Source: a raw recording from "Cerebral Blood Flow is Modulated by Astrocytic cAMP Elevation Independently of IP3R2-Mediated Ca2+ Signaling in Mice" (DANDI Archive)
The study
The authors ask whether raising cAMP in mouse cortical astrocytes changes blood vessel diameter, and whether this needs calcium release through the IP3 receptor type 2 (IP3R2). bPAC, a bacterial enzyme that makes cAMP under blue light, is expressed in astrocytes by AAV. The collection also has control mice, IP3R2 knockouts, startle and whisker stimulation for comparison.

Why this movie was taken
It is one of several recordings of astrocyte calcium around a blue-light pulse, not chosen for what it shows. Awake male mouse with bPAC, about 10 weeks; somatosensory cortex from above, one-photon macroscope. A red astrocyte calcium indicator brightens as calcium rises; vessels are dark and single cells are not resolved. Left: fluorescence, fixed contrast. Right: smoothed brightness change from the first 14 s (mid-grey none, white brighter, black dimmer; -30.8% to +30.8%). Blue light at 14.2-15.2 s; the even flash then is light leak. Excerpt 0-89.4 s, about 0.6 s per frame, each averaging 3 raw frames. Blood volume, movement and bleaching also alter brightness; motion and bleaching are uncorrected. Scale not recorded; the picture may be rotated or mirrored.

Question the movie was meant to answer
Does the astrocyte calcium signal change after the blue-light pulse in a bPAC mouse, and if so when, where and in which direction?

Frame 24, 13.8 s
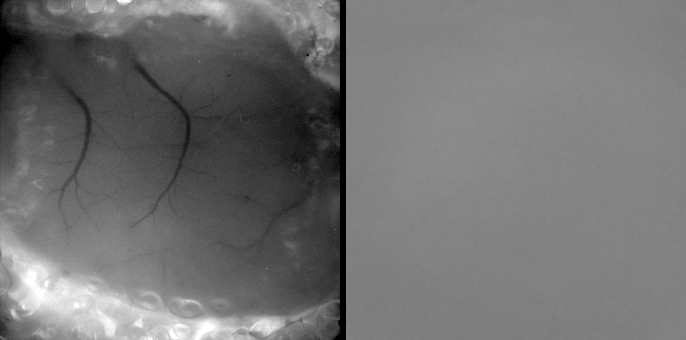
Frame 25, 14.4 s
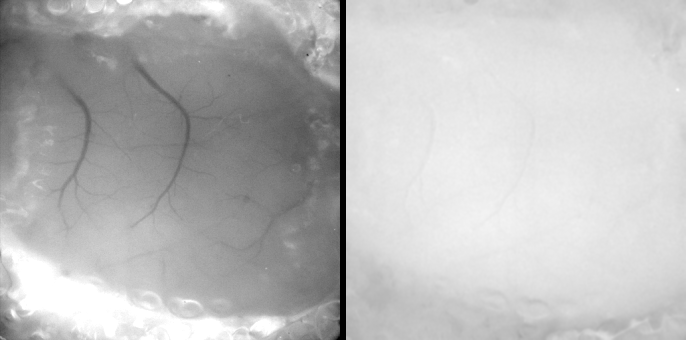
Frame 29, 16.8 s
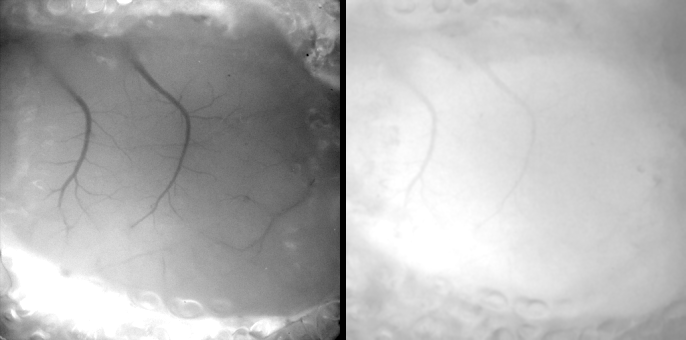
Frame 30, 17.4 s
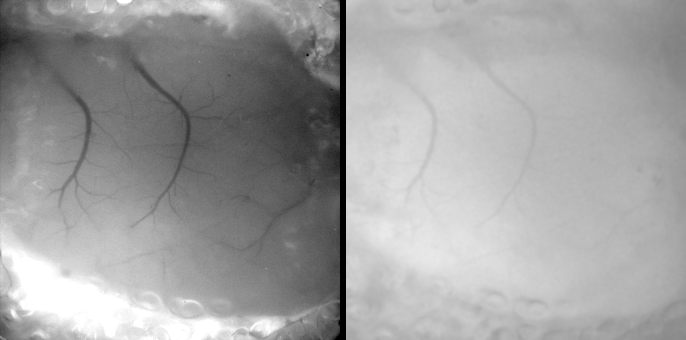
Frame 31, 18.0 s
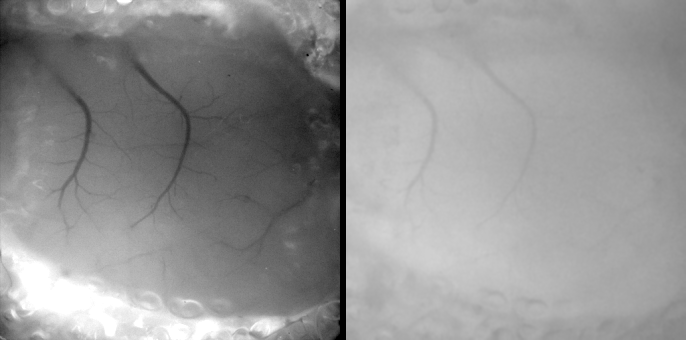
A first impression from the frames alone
Pooled astrocyte signal keeps growing after the blue light ends, in a fixed uneven pattern without a travelling front. Seen: after the even flash at 14.4 s, an uneven pattern appears at 15.0 s. By the notes, the signal peaks at 16.2 s (about 25% on average, 34% locally), about 1 s after light-off, then fades in place. Known: light leak stops with the light, and a photoactivated indicator can only relax in the dark. Inference: bPAC-made cAMP raises astrocyte calcium over a wide area at once, as expected if every lit cell is driven directly rather than recruited by its neighbours. The lower left maximum could be stronger bPAC or indicator expression, or stronger light.

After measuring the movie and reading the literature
Blue light briefly raises pooled astrocyte calcium signal
In all five recordings opened from mice whose astrocytes make cAMP under blue light, a one-second pulse was followed by a brightening of the pooled calcium indicator that was still growing slightly after the light went off, while the single control recording showed only the flash; what causes it was not tested.

Not tested, and needed for the causal claim: IP3R2 knockouts, a calcium-insensitive red protein, more controls, expression maps, a moved light spot. What follows separates the seen from the inferred.

Seen. A one-second blue pulse was given to mice with the light-driven cAMP enzyme bPAC in astrocytes. The flash is nearly even. In the first frame after it, the signal stands 20-46 points above baseline in 5 of 5 bPAC recordings, from apparently two mice, and below baseline in the one control. One frame later it is higher still in 5 of 5 (2.2-14.5 points), a step larger than any background step in 4 of 5. The growth is small in the main movie: 87% of the peak is already there, and changes of 3 points arise spontaneously over a few seconds (16% of windows). The light-locked level is the strong result; 'keeps growing' is the weaker one. The rise then fades in place by about 20 s, with a differently shaped hump at 21.6 s.

Against the first reader's inference. It took the missing front as a sign that each lit cell is driven directly. But spontaneous events, including those in the control, also rise almost together across the window, within 0.06-0.54 s in 10 of 11. Synchrony is therefore ordinary in this pooled signal and says little about mechanism. Two of five bPAC recordings, both from the second mouse, even peak later towards the far side. The uneven pattern is largely a matter of brightness: gain follows resting brightness in a straight line (r 0.93), and allowing for a constant background cuts the lower-left excess from 2.14-fold to 1.21-fold. That correction is taken from the same data, so it shows sufficiency, not proof. A remaining excess could be bPAC or light.

Artefacts. Light leak is excluded by the control. R-GECO1 photoactivates under blue light and relaxes in about a second; growth in the dark and the long tail do not fit, but the indicator's identity is not recorded. The control pulse followed a spontaneous event, so an arousal response could have been refractory there. Three-frame averaging blurs frames 25-26 and short lags but cannot make the later level.

Judgement. A bPAC-dependent astrocyte calcium rise is likely (about 75%). Direct drive cannot be told from recruitment. The source paper could not be opened; its record names calcium imaging in this preparation, so the time course is probably its own. The nearest paper opened, PMC8019746, used Gq drive with a slower rise under weak light; what is left is a fast rise after cAMP drive, with cause and route untested.

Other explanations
1) Light leak alone: rejected (about 1%); control is back at baseline by frame 27, bPAC movies are 20-46 points up. 2) Indicator photoactivation: R-GECO1 without calcium brightens about 50% after a 1 s 488 nm pulse and relaxes in about 0.6 s (about 1 s with calcium, where it dims); RCaMP does not. Growth in the dark and a 5-10 s tail do not fit; absent in 1 control, if it has the same indicator, which is not recorded. Main cause about 7%; a contribution at frames 25-28 is possible. 3) Arousal or startle from the flash: the control pulse came on the tail of a spontaneous event (6% until 12.6 s), so refractoriness could hide it there. Speed and 5 of 5 reliability argue against; shared near-synchrony with spontaneous events fits it. Main cause about 13%. 4) Blood volume: vessels appear to dilate, which should darken the image at 560 nm excitation; shapes the decay, about 3% as cause of the rise. 5) Spread between cells: main movie shows no gradient, but rec_16130131 peaks 0.064 s per block later towards the far side (about 0.8 s across) and rec_16130130 0.02 s per block. Whole-window light, pooled pixels and 0.6 s frames cannot exclude it.

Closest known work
Nearest opened: PMC8019746 (passages): 1 s blue light on opto-Gq (Optoα1AR) cortical astrocytes raises calcium, delay 5.7 s at 0.1 mW, 'rapid' at 1 mW, about 4.9 s onset to peak. Same: brief blue light, astrocyte calcium in cortex. Differs: Gq not cAMP, two-photon single cells, different light dose, so speeds are not a matched comparison. PMC10487464 (passages): same group's lineage, opto-Gq astrocytes, calcium without arteriole dilation; macroscope vessel imaging in awake mice. PMC12554215 (passages): red-light adenylyl cyclase in cortical astrocytes raises blood flow and evokes potentiation, also in IP3R2 knockouts; no astrocyte calcium time course in the passages read. PMC3586699 (passages): R-GECO1 photoactivation, the technical caution. PMC13355343 (passages): olfactory bulb astrocytes, calcium drives cAMP and beta receptors gave no calcium rise, which does not favour cAMP-to-calcium coupling in general. PMC5544736 (abstract only): red cAMP indicator with photoactivated cyclase. Left as possibly new relative to papers opened: a fast calcium-indicator rise after cAMP drive; the unread source paper probably already has it.

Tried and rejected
Movement (shifts 0.05 px or less in the main movie). Clipping (left panel agrees). No front as evidence of direct drive: rejected, since spontaneous events are near-synchronous too. A special site at the left vessel: rejected as main account, since the map follows resting brightness, correlates 0.81-0.86 with the second mouse, and in rec_16130120 the lower left is not stronger among usable blocks (57.7 against 58.9, mostly clipped). Dividing by spontaneous-event maps to cancel the indicator: unstable, because spontaneous maps correlate with the evoked map anywhere from -0.18 to 0.93 (one second-mouse window, -0.97, was a falling signal) and include blood volume; main ratios 1.45-1.65, others 1.2-2.6. Falling peaks across same-mouse recordings (76, 35, 25%) as desensitisation: not claimed; order, dose and bleaching unknown.
Averaging and excerpting: each frame averages 3 raw frames, so leak and response cannot be separated within frames 25-26 and lags under about 0.6 s are poorly resolved; smoothing of the right panel and pooled one-photon light can hide a fine front. They cannot create the 20-46 point level at frame 27 or its absence in the control processed alike. The 89.4 s excerpt holds one pulse.

